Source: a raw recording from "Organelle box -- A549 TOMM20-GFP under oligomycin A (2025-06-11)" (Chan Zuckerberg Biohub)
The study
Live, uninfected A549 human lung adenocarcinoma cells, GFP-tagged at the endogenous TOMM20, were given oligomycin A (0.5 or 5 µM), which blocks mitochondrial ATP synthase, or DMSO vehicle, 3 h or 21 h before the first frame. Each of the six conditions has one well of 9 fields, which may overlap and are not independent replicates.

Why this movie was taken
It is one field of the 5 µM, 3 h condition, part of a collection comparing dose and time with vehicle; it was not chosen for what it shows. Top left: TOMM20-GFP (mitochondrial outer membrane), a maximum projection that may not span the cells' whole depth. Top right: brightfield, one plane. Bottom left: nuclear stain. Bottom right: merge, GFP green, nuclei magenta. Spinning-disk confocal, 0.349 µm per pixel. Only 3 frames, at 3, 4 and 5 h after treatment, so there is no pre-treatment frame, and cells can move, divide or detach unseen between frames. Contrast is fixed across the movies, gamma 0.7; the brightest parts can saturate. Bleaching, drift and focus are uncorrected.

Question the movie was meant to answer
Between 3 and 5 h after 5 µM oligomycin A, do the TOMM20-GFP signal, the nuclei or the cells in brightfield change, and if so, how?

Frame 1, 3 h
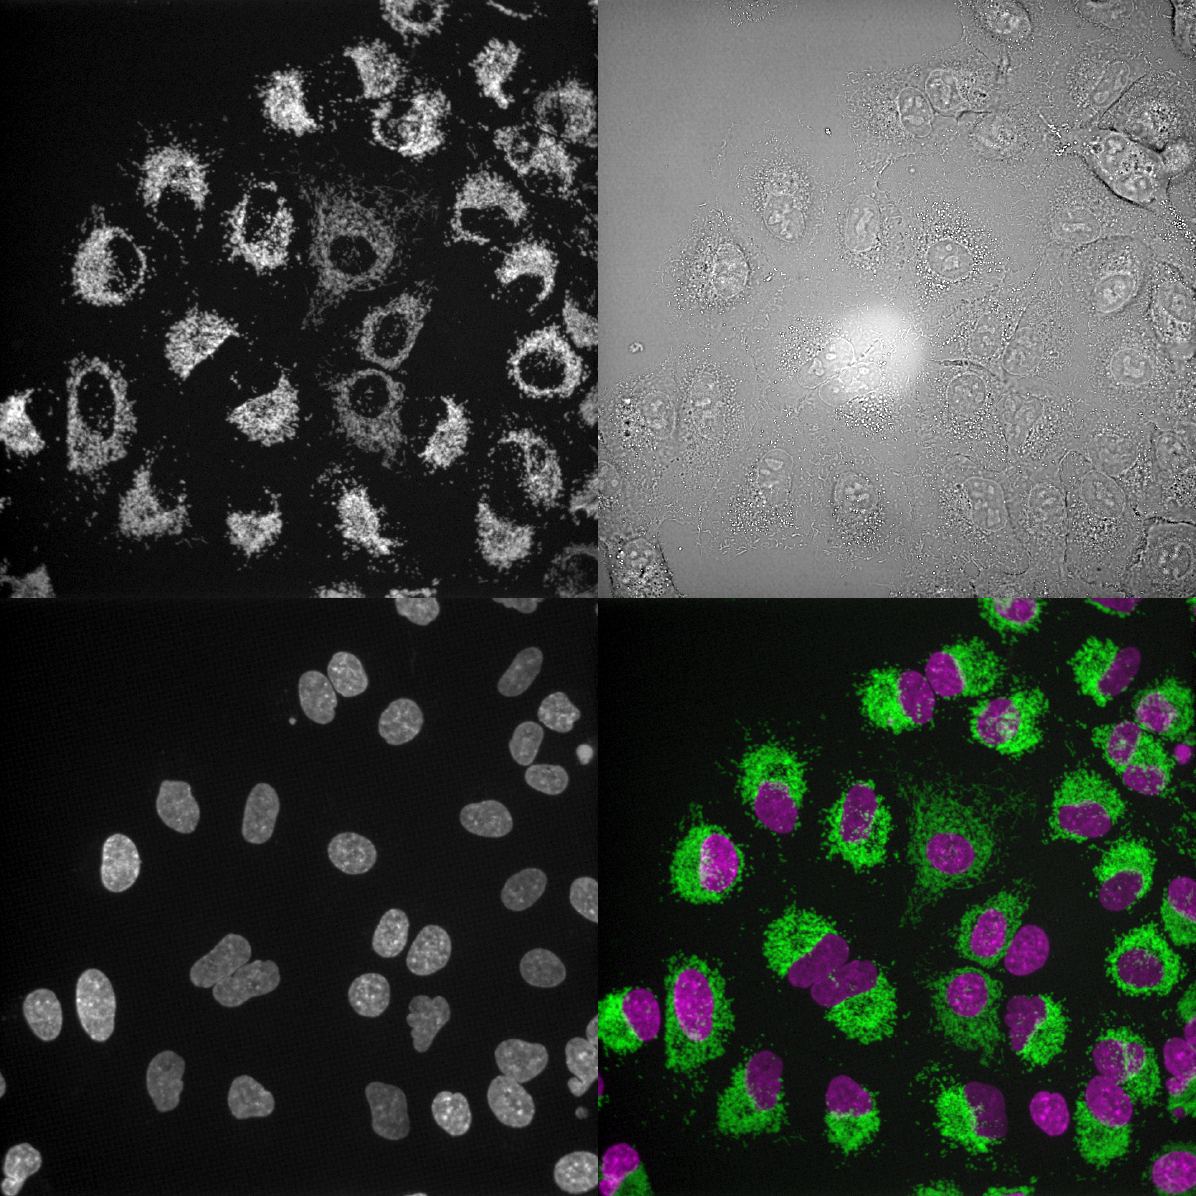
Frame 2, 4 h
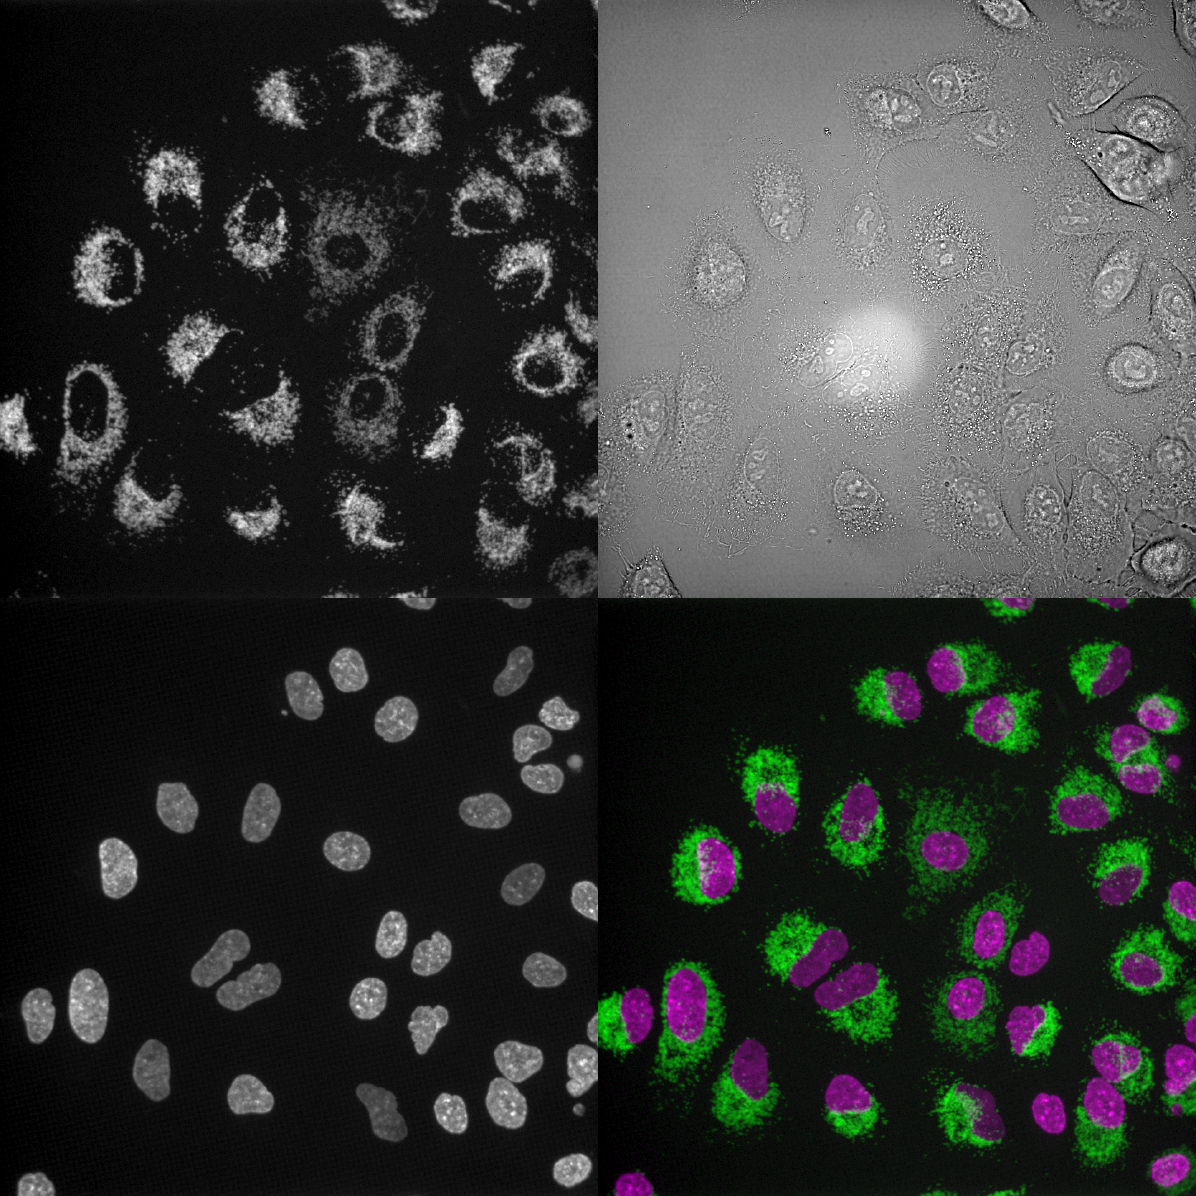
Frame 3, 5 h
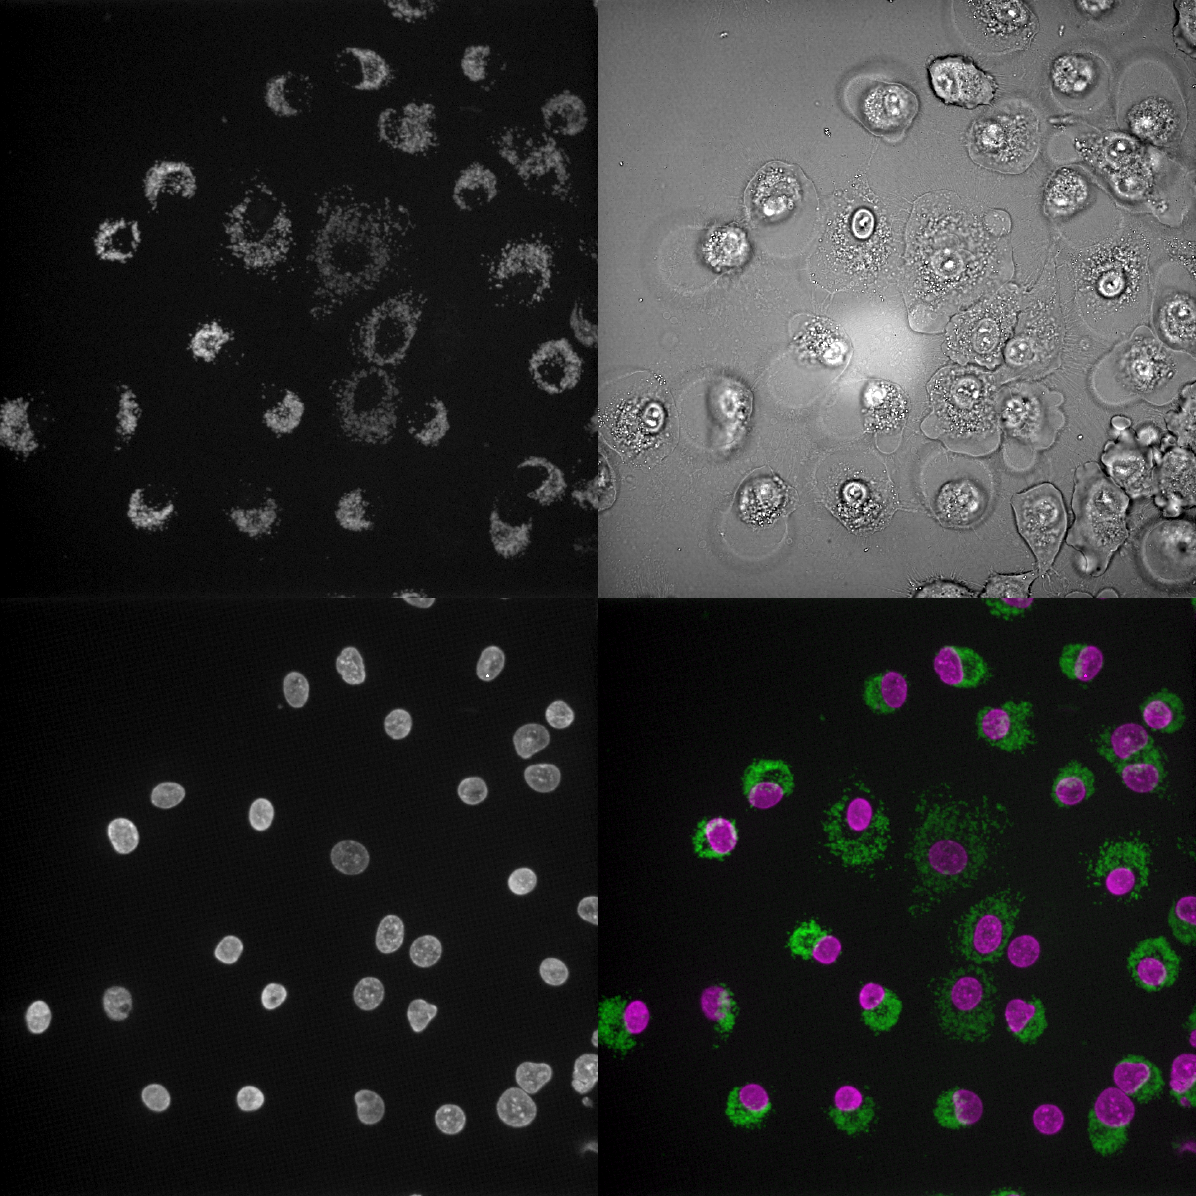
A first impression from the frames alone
Nuclei shrink while the same cells push out large clear balloons. Frames: between 4 and 5 h the nuclei of ballooning cells fall to roughly half their projected area, while the same cells gain clear balloons as wide as or wider than the granular cell body. Established: in simple oncotic swelling water enters the whole cell, and the nucleus tends to swell or hold its size rather than shrink. Inference: fluid may be partitioned, with a contracting or gelled cell body squeezing cytosol into a detached membrane while the nucleus is compressed or loses water. Lost flattening could also reduce projected area without any volume loss, so the paradox holds only if nuclear volume falls.

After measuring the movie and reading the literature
Nuclei look smaller as dying cells balloon
Within one hour, in one well of lung cancer cells given high-dose oligomycin, 27 of 33 cells that pushed out large clear balloons also had nuclei whose outline fell below 60% of its earlier area, but without nuclear height we cannot say whether the nuclei lost volume or only rounded up.

The test that the paradox needs, nuclear volume, cannot be run on these pictures, so the claim that swelling cells have shrinking nuclei is limited here to nuclear outlines.

That much is real. Between 4 and 5 h most cells of this field pull in and many push out clear balloons about 18-26 µm wide. In three fields of the well, 27 of 33 balloon cells had nuclei fall below 0.6 of their earlier area, against 6 of 26 cells with small blebs or skirts, 1 of 19 with none and 0 of 90 in three other wells. Medians are 0.53, 0.70 and 0.76. The difference holds in each field, without ambiguous cells and after adjusting for starting area. Threshold and drift do not explain it. Scoring was not blind and it is one well. The link is not exclusive: at a cut of 0.7, half of the bleb cells also qualify.

What it means is open. A flat nucleus about 6 µm tall would, on becoming a sphere, lose this much outline at constant volume, and a projection would show exactly that. Against retraction as the whole story, TOMM20 spread contracts equally in balloon and bleb cells (0.55, 0.52) although nuclei differ, and 6 of 33 balloon cells with little contraction still have small nuclei. Stain does not decide: it is more concentrated in balloon cells of the main movie, but not significantly in the other two fields, and the pooled rise is no more than in DMSO.

The cause is untested too. No death marker is present. Cells at 21 h in the same dose are mostly intact, and mild shrinkage occurs in the last frame of every well, DMSO included. TOMM20 signal also falls everywhere, to 0.41 in the main movie and 0.83 in DMSO. Imaging stress combined with drug, or a disturbance of this well, fits as well as oligomycin alone.

The pairing is known in kind. In pyroptotic macrophages balloon-like protrusions appear and nuclei round up and condense at membrane rupture (PMC6294780). Two studies found no nuclear volume change on energy deprivation (PMC12945098; PMC4635527), so any volume loss here more likely belongs to the death process; this is inference. What is new is only the pairing in this cell and treatment, with its graded count. The record reports none of it. The original 3D nuclear stacks, a rupture dye and independent wells would decide.

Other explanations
The first three are exclusive readings of nuclear size and sum to about 1 with an artefact or other remainder; the fourth concerns the trigger and overlaps all of them.
1) Loss of flattening at constant nuclear volume: about 40%. For: geometry and rounder outlines. Against: equal TOMM20 contraction but different nuclear areas; 6 of 33 balloon cells with little TOMM20 contraction still have small nuclei.
2) Rounding plus true condensation as part of cell death: about 45%. For: refractile nuclei in several cells (by eye), mean stain in the main movie. Against: stain rise not significant in the other two fields; dye level drifts in controls.
3) Fluid partition or squeezing, nucleus losing water into the balloon: about 10%. For: graded link with balloons. Against: half of bleb cells (13/26) and 7/19 cells without blebs have nuclei below 0.7; no volume or cytosol marker.
4) Trigger is imaging stress or a disturbance of this well, with or without oligomycin: about 40%. For: milder shrinkage in the last frame of every well, DMSO included; intact 21 h cells. Against: strong form only in 5 µM 3 h; a single well cannot separate drug from well.
5) Segmentation, drift or bleaching as the whole account: under 3%.
Projection: GFP is a maximum projection; how the nuclear channel was reduced is not stated. A projection or limited depth turns a flat-to-tall change into area loss, so it could produce the apparent shrinkage without volume loss. It cannot produce the outline change itself or the balloons, which are in single-plane brightfield. Focus may affect brightfield sharpness and refractility.

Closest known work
Nearest: PMC6294780 (opened, selected passages). Pyroptotic macrophages show balloon-like protrusions, and Hoechst-stained nuclei round up and condense (Feret diameter) together with membrane rupture; cells swell by up to 50% before lysis. Same: balloons with smaller, rounder nuclei in live cells. Different: macrophages, gasdermin D trigger, rupture dye, fine time steps. Left as new: the pairing in A549 in an oligomycin well, and its graded cell-by-cell count.
PMC10329692 (opened): ethanol-stressed neuronal cells show blebbing, nuclear condensation and mitochondrial fragmentation, reversibly. Different: cell shrinkage, apoptosis-like blebs.
PMC4480731 (opened): UV/cold shock gives one large bubble per cell with condensed nuclei, attributed there to nitric oxide gas from the nucleus. Different trigger and origin.
PMC12945098 (opened): ATP depletion left nuclear volume unchanged in U2OS. PMC4635527 (opened): oxygen/nutrient deprivation compacted chromatin without significant nuclear volume change. Both speak against energy loss alone shrinking nuclei.
PMC8293990 (opened): pyroptotic swelling and blebbing in astrocytes; no match for nucleus.
PMC3513597 (abstract only): oncosis review, sodium influx, swelling and blebbing.
No report found for A549 under oligomycin; searches matched titles and abstracts only.

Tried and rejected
Threshold artefact and drift: rejected. Starting-size difference: rejected as the reason for the balloon link. Ambiguous scoring: dropping 7 cells changes nothing. Body retraction as sole driver: weak link only (nuclear ratio versus TOMM20 spread rho 0.37 overall, 0.36 within balloon cells); this spread measure is limited by crowding and by the dimming of TOMM20. Summed stain as a volume or DNA measure: unusable, 0.65 in balloon cells while rising in DMSO and 5 µM 21 h. Mean stain as proof of condensation: significant in one field of three. Earlier 3-4 h shrinkage as predictor: none (rho -0.04). Simple dose-and-time effect of oligomycin: not supported by the 21 h movie. Blister/gas/UV searches mostly irrelevant; one guessed paper id was unavailable. My earlier statement that balloon cells 8 and 12 stay spread is narrowed: TOMM20 spread is 1.05 in 8 but 0.71 in 12.

